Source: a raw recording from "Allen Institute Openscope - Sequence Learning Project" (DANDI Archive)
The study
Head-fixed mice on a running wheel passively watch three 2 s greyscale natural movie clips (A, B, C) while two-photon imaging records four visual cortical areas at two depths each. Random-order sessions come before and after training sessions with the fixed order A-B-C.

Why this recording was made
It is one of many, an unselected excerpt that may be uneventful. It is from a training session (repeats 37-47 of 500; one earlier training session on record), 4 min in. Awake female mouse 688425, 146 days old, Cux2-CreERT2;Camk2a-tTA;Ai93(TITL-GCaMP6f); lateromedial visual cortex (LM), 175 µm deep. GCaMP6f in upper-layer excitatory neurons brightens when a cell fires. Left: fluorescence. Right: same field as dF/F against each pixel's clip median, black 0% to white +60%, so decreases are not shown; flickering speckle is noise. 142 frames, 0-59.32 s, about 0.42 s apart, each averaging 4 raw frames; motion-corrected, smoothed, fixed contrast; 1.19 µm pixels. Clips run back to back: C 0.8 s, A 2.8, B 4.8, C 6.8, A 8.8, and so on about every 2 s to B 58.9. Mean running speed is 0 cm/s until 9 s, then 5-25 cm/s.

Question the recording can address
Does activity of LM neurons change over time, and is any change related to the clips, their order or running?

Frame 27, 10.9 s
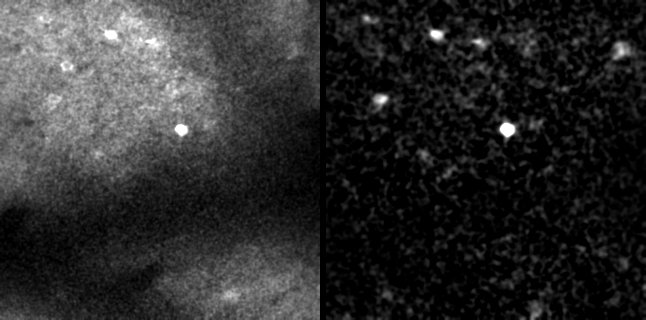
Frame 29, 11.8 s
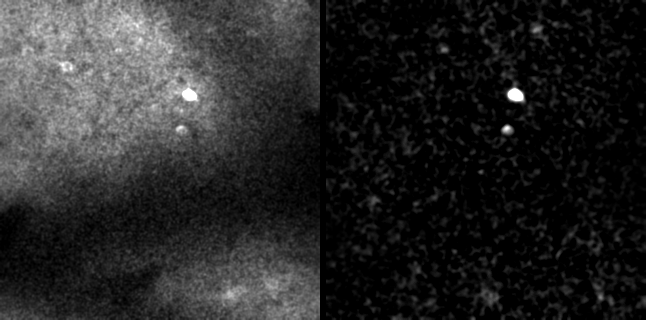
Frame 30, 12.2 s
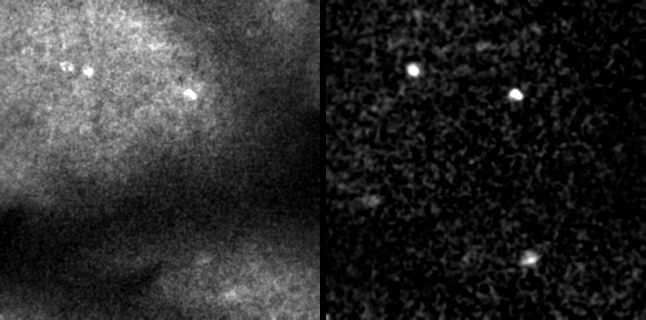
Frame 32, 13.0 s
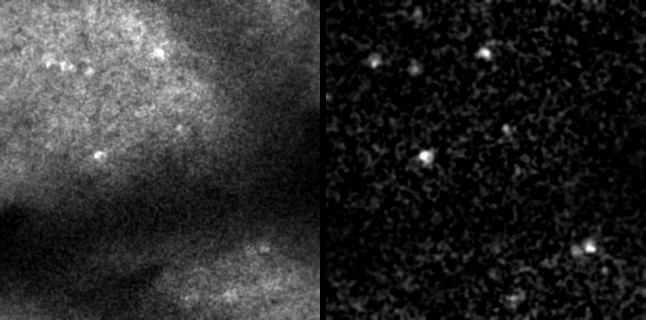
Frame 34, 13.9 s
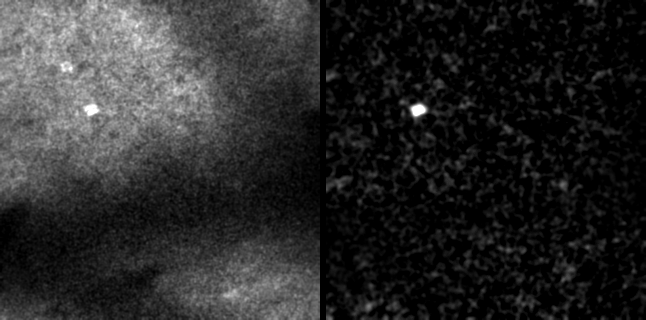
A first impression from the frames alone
A distant trio of neurons may fire together at any clip phase, as a clip-independent ensemble. Seen: at 10.9, 33.7 and 47.1 s the edge soma is bright together with a soma below the ring and another near the upper border, although these times fall just after B onset, 0.9 s into A and just after B onset. The soma below the ring is also raised, usually weakly, with the edge soma at 20.2 s (late C) and 46.7 s, and possibly at 16.8 s. The cells are over 100 µm apart. The notes treat the edge soma as a lone unreliable cell. Inference: a shared spontaneous or arousal input could recruit a fixed group regardless of clip. Diffuse dF/F is also raised in most of these frames, so a small focus shift that reveals the weaker partners is the main rival.

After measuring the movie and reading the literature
Three distant neurons fire together on two days
In one mouse, three visual-cortex cells about 100-210 micrometres apart fired together in 3 brief events in one minute and in 2 more the day before, but barely as a trio three days later, and most of these joint events fell near the end of the same film clip.

Three well-separated LM cells do brighten together at 10.9, 33.7 and 47.1 s. They are soma-shaped, 97-213 µm apart, and clear of noise each time. These joint events are 3 of 8 edge-cell, 3 of 5 below-ring and 3 of 5 upper-cell events; the rest are partial or solitary.

The claim needed tests that cannot be run here: eye position and pupil, the full session, and crosstalk with the paired imaging plane. The cause is therefore untested. One test that could be run came out weak: allowing for the choice of the best trio in the field, p is 0.07 in this clip.

The other tests favour real co-firing. Correlations of 0.55-0.64 exceed the 0.17 left by shuffling whole clip cycles, vanish with a jitter of 1-3 s, do not depend on ROI size or neuropil weight, and fall to zero just outside the cells. Frames 27 and 113 are bright and structurally unusual, but frame 81 is not and the constant bright cell is unchanged. Averaging four raw frames limits "together" to about 0.4 s but cannot create it.

The same cells, registered to a session one day earlier with a still mouse, were again the most correlated trio of 34,220. This rests on two joint events in one 7 s stretch and disappears without it, so the rank overstates the evidence. Three days later, in random order, the trio did not hold: edge and below gave 0.51, upper 0.10 and 0.06, and outside the ends of clip A all three pairs were near zero. Repeat: 1 of 2 same-mouse movies.

"Clip-independent" is mostly not supported. In the main movie all three cells are phase locked after correction (p 0.009 or less) and prefer the end of clip A. In random order the edge cell keeps this whatever follows (p 0.0004), below weakly (p 0.03), upper not (p 0.68); the day before none shows it (p 0.16-0.45). Four of six joint events over the three movies lie near an A end; the case for clip independence rests on two, at 33.7 s here and 47.5-49 s the day before. On the two training days correlations outside A-end windows stay at 0.41-0.80.

The best reading is correlated variability among three cells with an overlapping, unreliable late-A preference. Gaze-gated visual drive is the main rival. Matched pairs across the field also keep their correlations between days (Spearman 0.37 without the trio), so this trio is one instance of a general structure. The nearest paper opened, PMC8376248, already reports ensembles that recur or drop out over days in mouse visual cortex; PMC8397750 reports movie episodes with variable gain. Only the example in LM with ordered clips is new, and it says nothing beyond these three cells in one mouse.

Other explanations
1. Gaze- or pupil-gated shared visual drive: cells with overlapping receptive fields see the same feature only at certain eye positions. Fits unreliable late-A responses and clustering within 44-52 s the day before. Edge plus below at 19.4 s in grey does not exclude it, since grey began 0.5 s earlier, after A. No eye data. About 25%.
2. Focus shift or tissue brightening: frames 27 and 113 are bright and structurally unusual, and non-ROI patterns at event frames are slightly alike (27 vs 113 r 0.27, 99.9th percentile). Against: frame 81 is ordinary, the constant ring cell does not change, partial r 0.59/0.57/0.51, day-before events at 63-85th brightness percentile, displaced ROIs give about 0. About 4%.
3. Selection by eye among many cells: p 0.07 in this clip. The pre-named trio ranks 1 of 34,220 the day before, though that rank comes from one epoch with autocorrelated signal and so overstates the evidence. About 6%.
4. Running: not necessary; speed was 0 throughout rec_16015306.
5. Shared clip tuning with no shared variability: predicts r about 0.17, observed 0.56-0.64. Insufficient alone.

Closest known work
Nearest: PMC8376248 (opened by keyword passages), Long-term stability of cortical ensembles. Same: L2/3 pyramidal cells in awake mouse visual cortex, coactive groups in spontaneous and evoked activity, many kept over days and others present in one session only. Differs: blue screen and gratings, ensembles found statistically over 5 min sessions, up to 46 days.
PMC8397750 (opened by passages): V1 natural-movie responses as sparse episodes fixed in movie time with variable gain, with episodes overlapping across neurons. Matches the unreliable late-A responses. Differs: V1, weeks.
PMC5955581 and PMC7012453 (opened by passages): V1 covariation beyond stimulus (and running, in the latter) predicts single-trial activity; triplet motifs. Differs: gratings and grey screen, V1.
PMC4040453 (opened by passages): signal and noise correlations in mouse V1. Background.
Left as new: only this example in LM with ordered movie clips.

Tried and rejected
Lateral motion: shifts 0.3 px or less. Brightness and structure drift as sole cause. ROI size, neuropil weight and halo. Slow shared epochs: 1.3-2.9 s jitter abolishes the correlation in the main movie and the day before. Rayleigh test on event phase was not significant for edge and below (p 0.70, 0.30), but few events; the trace-based test with phase correction was. Dropping any one joint event in the main movie leaves r 0.45-0.66. Two other partners of the edge cell, (295,51) and (152,41), were dim and gave 0.33 and -0.11 with it in the random session.
Data handling: averaging 4 raw frames (0.42 s) can hide order or lag within a frame, so "together" means within about 0.4 s; it cannot make separate cells correlate. One plane only, so no optical projection was made. The 1 min excerpts limit counts and may overstate stability.

